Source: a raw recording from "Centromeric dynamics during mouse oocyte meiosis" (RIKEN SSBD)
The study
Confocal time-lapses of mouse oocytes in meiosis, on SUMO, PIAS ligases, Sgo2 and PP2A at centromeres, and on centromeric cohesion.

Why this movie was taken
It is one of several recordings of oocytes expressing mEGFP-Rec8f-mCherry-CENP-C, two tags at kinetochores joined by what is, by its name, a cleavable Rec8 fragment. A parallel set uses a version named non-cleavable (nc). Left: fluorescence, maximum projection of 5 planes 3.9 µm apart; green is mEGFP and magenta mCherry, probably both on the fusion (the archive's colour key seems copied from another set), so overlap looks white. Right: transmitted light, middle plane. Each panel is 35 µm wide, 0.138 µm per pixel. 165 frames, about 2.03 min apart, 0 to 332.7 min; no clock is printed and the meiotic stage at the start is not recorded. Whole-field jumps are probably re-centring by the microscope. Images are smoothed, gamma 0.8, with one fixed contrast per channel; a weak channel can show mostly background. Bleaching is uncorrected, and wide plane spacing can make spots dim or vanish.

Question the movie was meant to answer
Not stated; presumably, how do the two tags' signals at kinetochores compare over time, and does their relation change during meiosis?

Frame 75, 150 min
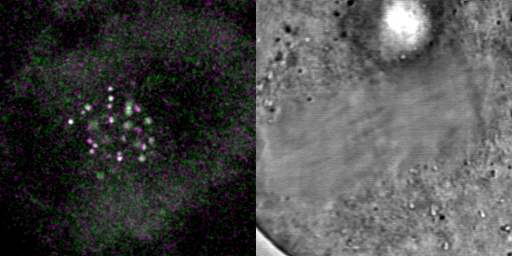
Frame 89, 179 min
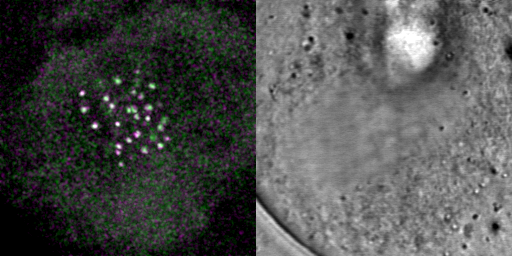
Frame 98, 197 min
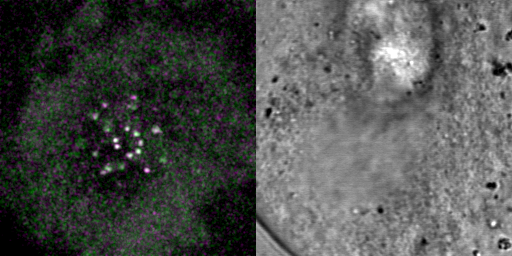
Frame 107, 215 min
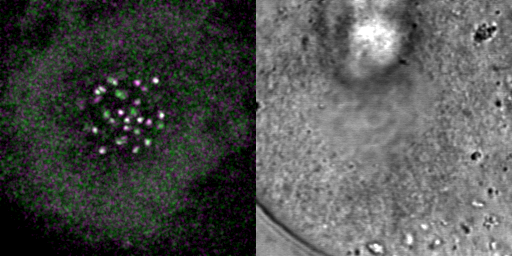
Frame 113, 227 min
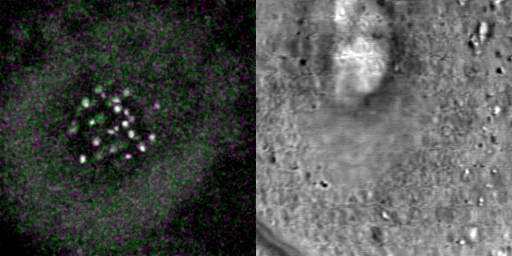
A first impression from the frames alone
A refractile body sweeps past the spindle as the spindle turns end-on, suggesting that the oocyte contents roll as a unit. Seen: at 0-130 min a sharp bright disc with a dark rim lies on the cortex-distal side of the kinetochores. From about 140 min it loses focus. By eye, it then moves along roughly the old spindle axis, passes closest to the kinetochores at about 250-270 min, when the homologous pairs merge, and recedes on another side by 333 min. The direction to the nearest visible cortex turns in the same sense. The summary left open whether the spindle rotated inside the oocyte or the oocyte rolled. Inference: a body above the imaged plane that shifts along the spindle axis as the spindle tilts is what rigid rolling predicts. The body could be an oil droplet left by microinjection, and its buoyancy could even drive the roll. Spindle rotation alone would not carry the body and the cortex direction with it.

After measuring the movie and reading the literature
An injected oil droplet drifts past the spindle
In one mouse egg cell a round, oil-like drop slides past the division spindle as the spindle turns end-on; from the two-dimensional movie the drop and spindle do not fit one rolling body over the whole period, but an early partial roll cannot be ruled out.

First the limits. A true test of rolling needs one 3D rotation fitted to droplet, granules, cortex and kinetochores. The movie is a projection of five widely spaced planes plus one transmitted plane, so depth is missing. Granules decorrelate too much between frames to decide, and every movie opened contains a body, so there is no droplet-free control.

What is seen, in one oocyte: a round body lies 15-17 um from the kinetochores until about 150 min, passes at about 7 um at 240-258 min and ends about 16 um away on another side. Its path runs roughly along the old spindle axis. The spindle zone shortens from 36 to about 17 um between about 150 and 210 min, and homologous kinetochores overlap near 270 min. The cortex bearing is steady during the main tilt and turns mainly later, on weak fits. Bodies of this kind occur in all six movies viewed. Microinjection oil is the natural reading, but it is an inference.

Does everything roll as one? Until 270 min a rigid rotation describes the droplet acceptably (rms 2.2 um), and the steady cortex does not exclude it, because a symmetric 80-degree roll would look the same. Over the whole path, straight drift fits better (1.8 against 2.4-2.7 um), and the early rigid fit misses the last frames by 4-9 um. The droplet bearing turns 93 degrees counterclockwise while its two lobes keep their direction in 15 of 16 frames, although a ghost image could contribute. Frame-to-frame matching has the kinetochore plate turning clockwise; an independent polar test supports this late (P = 0.027) but is null in three of five windows, so I lean on it little.

In L9, the one other movie tracked, a droplet moves about 26 um past a mostly end-on kinetochore plate while cortex distance stays at 12.6-14.5 um. That shows a sweep without the strong preceding tilt, though small tilts would escape the measure and the spindle looks side-on again at the end. The other four movies were viewed, not tracked.

Passive oil-droplet motion in meiosis I is published: PMC7054987 reports centring by actin-dependent active diffusion. My 0.13 um/min is relative to kinetochores and not comparable with its 0.024 um/min; I did not test centring. The source paper was not found. The event is correctly seen; whole-period rolling is not supported, early partial rolling remains open, and cause is untested.

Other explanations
(1) Rigid roll of all contents throughout 150-333 min: about 0.08. For: path along spindle axis, defocus, late cortex turn. Against: late misprediction, fixed lobe direction, opposite plate rotation. (2) Early or partial roll (about 150-270 min), then independent motion: about 0.24. For: rms 2.2 um to 270 min; an 80-degree roll that carries the spindle symmetrically through the equator keeps cortex distance at 19.4-21.9 um and direction within a few degrees. Against: nothing requires it. (3) Stage re-centring: under 0.03, since vectors are measured within a frame; z refocusing may add to the defocus. (4) Buoyancy-driven roll: about 0.03, untested; droplet density and gravity direction unknown. The oil used in PMC7054987 is 1.9 times as dense as water, but need not be the oil here.

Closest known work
PMC7054987 (opened): oil droplets injected into mouse oocytes move through the cytoplasm in prophase I and meiosis I; 92% (11 of 12) were centred before polar body extrusion, mean centring velocity 0.024 um/min in meiosis I and 0.10 in prophase I, no movement with cytochalasin D, while the spindle goes off-centre. Same: a passive droplet moves in a meiosis I oocyte, separately from the spindle. Different: motion in the oocyte frame, deliberate dense droplets, no spindle tilt in the passages read. Left as new: only that a droplet's sweep coincides with a spindle tilt in 1 oocyte. PMC8448345 (abstract only): spindle rotation in metaphase II after fertilization.

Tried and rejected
Granule block tracking: only 98 of 164 frame pairs had at least 4 confident blocks and most matches were near control level; inconclusive, not counted as absence. First circle fit to cortex failed visually, replaced in a check. Cortical curvature gave 15-34 um plane radius, too uncertain. Constant cortex distance was expected to exclude rolling; the search showed it does not. Polar plate-rotation test null in three of five windows, though a synthetic rotation was recovered. Autocorrelation peaks before 219 min are not reliable pair offsets. The time-reversed control (2.7 um) is close to the rigid fit (2.4-2.7 um), so that fit has little power. Lobe direction may be an optical ghost of one defocused drop. L9 plate aspect ratio is insensitive to small tilts.

